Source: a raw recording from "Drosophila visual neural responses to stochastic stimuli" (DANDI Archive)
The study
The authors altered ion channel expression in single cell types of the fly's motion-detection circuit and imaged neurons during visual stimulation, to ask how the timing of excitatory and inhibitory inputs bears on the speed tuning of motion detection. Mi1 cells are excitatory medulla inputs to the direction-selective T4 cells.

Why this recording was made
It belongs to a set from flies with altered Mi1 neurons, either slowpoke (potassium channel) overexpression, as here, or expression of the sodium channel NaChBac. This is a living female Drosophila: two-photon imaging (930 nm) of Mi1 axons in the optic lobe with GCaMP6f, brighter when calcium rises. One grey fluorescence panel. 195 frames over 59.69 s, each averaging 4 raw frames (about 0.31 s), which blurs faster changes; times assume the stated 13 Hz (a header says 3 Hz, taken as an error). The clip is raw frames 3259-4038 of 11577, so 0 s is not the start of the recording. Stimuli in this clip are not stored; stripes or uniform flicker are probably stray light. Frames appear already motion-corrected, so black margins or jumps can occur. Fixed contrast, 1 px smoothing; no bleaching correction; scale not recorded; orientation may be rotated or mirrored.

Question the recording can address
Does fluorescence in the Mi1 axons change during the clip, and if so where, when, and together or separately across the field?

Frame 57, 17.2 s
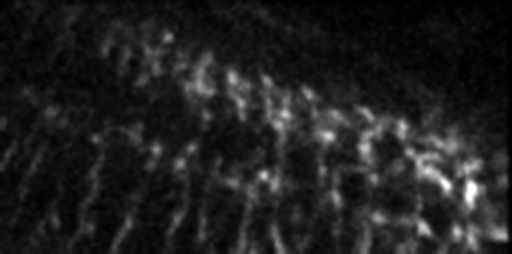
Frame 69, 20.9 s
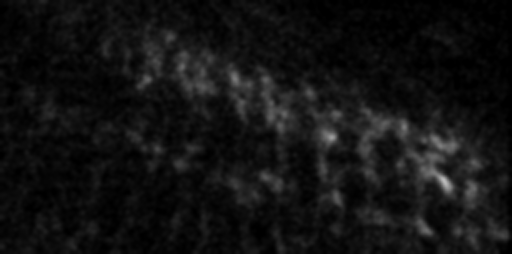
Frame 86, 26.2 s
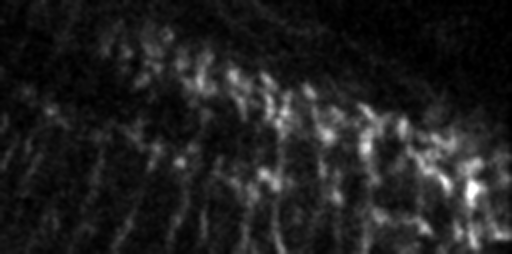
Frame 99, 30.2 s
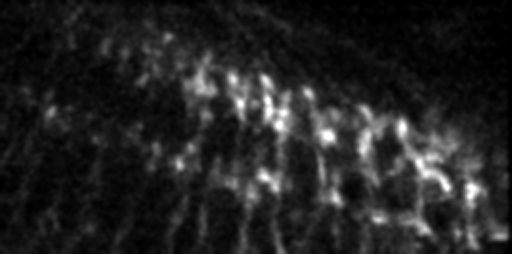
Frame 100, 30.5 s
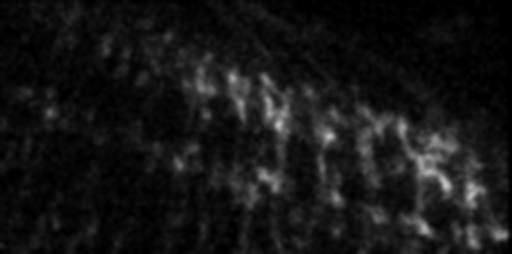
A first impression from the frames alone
A few columns brighten alone while the rest of the Mi1 array is falling. Seen: during the third decline (21.2-22.8 s) this group brightens in both tiers. It passes its own 19.7 s level and returns to the floor by 23.7 s, while central and brighter-end arbors keep dimming. I saw no comparable event in the other five low phases. Inference: a local input to a few columns, spontaneous activity, or release from inhibition could raise calcium there outside the shared cycle. Against this, the shafts of these columns stay dark, and the distant fine outer arbor is unusually compact at 22.2 s, so a tilt in focus is a serious rival.

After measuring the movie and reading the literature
A small Mi1 patch lights up alone
In one of six quiet spells in a one-minute recording of a fly's visual neurons, a patch about two or three columns wide brightened for about two and a half seconds in two layers while the rest of the imaged array dimmed; it looks like a real calcium signal, but what caused it could not be tested.

The cause of this event could not be tested: the stimulus is not stored, there is no second channel or z-stack, and no unmanipulated fly. What follows concerns one event in one fly, in 1 of 6 low phases of a 60 s excerpt.

Mi1 fluorescence here rises and falls across the field about every 10 s. In the third decline one patch in the fainter half brightens while the centre and bright end fall to floor. It occupies the upper tier and two lower-tier varicosities aligned with the tilted columns. The main arbor drops to 158 by frame 68, climbs to 254 at frame 74 and is near its floor of 61 by frame 79. It passes its 19.7 s level; the other four arbor and varicosity boxes do not. In a search that left each phase out of its own baseline, this phase reached z 18.7 with 65 tiles above 6 in consecutive frames; the other five reached at most 7.5, with none.

The reader feared focus tilt. Field shift in frames 70-75 is at most 0.75 px, the patch itself holds position, and structure outside it looks like any low-phase frame. Dark shafts were given as an objection; the neurites between tiers are in fact raised (z 4-8), only those below the lower tier are near floor. All 8 event frames have a pattern unlike the driven one (r 0.34-0.62), whereas every single driven frame resembles it (at least 0.88). I infer one or a few Mi1 neurons; cell identity is not shown.

Several results weaken the picture. Frame 73 dims across most of the field, so a brief disturbance occurred within the event. Its pattern is detectable from frames 67-69, so it overlaps the decline. The left neighbour rises slightly at first. Decay, 0.50-0.56 s, lies in the range of driven offsets but does not single out calcium, and for the lower varicosity it is slower than they are. An axial shift limited to the patch is not excluded.

For the trigger I give internal activity and a local visual event nearly equal weight, since activity is staggered across the field. Rebound would be expected after other offsets but appears after 1 of 6. One of five other movies, from a NaChBac fly, has a clear isolated event in 87 quiet frames, larger and faster; the other four cannot test it. Slowpoke cannot be blamed.

The source paper was not readable; its record is silent. The nearest paper opened, PMC13211874, reports evoked Mi1 calcium. Averaging and contrast scaling cannot create a local 8-frame event. The deciding data are the stimulus file and the full 13 Hz recording.

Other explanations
1) Local axial movement or tilt, about 8%. For: frame 73 dip; event shape and a spot differ from the driven map. Against: stable position, unchanged structure outside, neighbours near floor, neurites and both tiers rising together, graded 8-frame course. Not tested: z-displacement directly. My earlier argument that no static structure is bright enough is withdrawn: a pixel of 704 exists in some low frame, above the event's 606, and other planes were not imaged.
2) Local visual input (structured stimulus, reflection, the fly's leg), about 42%. For: field ends differ in time (left/other correlation down to 0.18 in driven phases; this very offset spans 66.0 to 67.9). Against: seen in 1 of 6 low phases. Untestable without the stimulus.
3) Late offset of the shared response, under 5%. Against: the main arbor fell 233 to 158, then rose to 254; shape differs. Caution: its pattern starts to appear by frames 67-69.
4) Rebound or release from inhibition, about 10% (inside the 45%). For: follows an offset. Against: 1 of 6 offsets only (the first at the very start of the clip).
5) Slowpoke effect: cannot be judged; n = 1 fly with the event, no control; 0 of 2 other slowpoke movies show it, but both are unfair tests.
6) Noise or stray light: effectively excluded.

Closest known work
Nearest opened: PMC13211874 (passages): GCaMP6f two-photon imaging of Mi1, full-field flashes, C2 feedback inhibition suppresses Mi1. Same cell and indicator; evoked, trial-based responses, and no passage returned for 'spontaneous'. Left over: a single isolated patch event between shared responses, cause unknown.
PMC6823504 (opened, passages): Mi1 voltage and glutamate imaging at about 13 Hz with full-field stochastic stimuli; stimulus-locked filters only.
PMC8891015 (opened, passages): patch recordings show Mi1 receptive fields with local white noise; supports the local-visual rival.
PMC12487611 (opened, passages): NaChBac can raise spontaneous activity but lowers excitability in Kenyon cells; different cells.
PMC7485980, PMC5435463 (opened, passages): background only.
PMC6079023 (abstract only): L1 stimulation lowers Mi1 calcium; background. I read passages, not whole papers, so absence from them is weak evidence.

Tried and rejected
Tested and not supported: in-plane motion, broad focus change, noise with selection bias removed by leave-one-phase-out search, delayed offset, repeats in the other 5 low phases. The earlier 17 sd figure came from a mask drawn on the event and is replaced by a check. Frame 172 bump and a rec_15982217 rise at frames 29-36 (crop edge and outer fibres) not counted. Not possible here: raw 13 Hz traces, axial displacement, stimulus, controls, rest of the recording.
Data processing: 4-frame averaging could hide a faster rise and blur the frame 73 dip, but is the same everywhere and cannot make a local 8-frame event. Fixed contrast and 1 px smoothing likewise. Prior motion correction was global as far as known; a local warp is not excluded. A single optical plane can hide or reveal processes. The 60 s excerpt (780 of 11577 raw frames) makes 'once' a statement about this excerpt only.

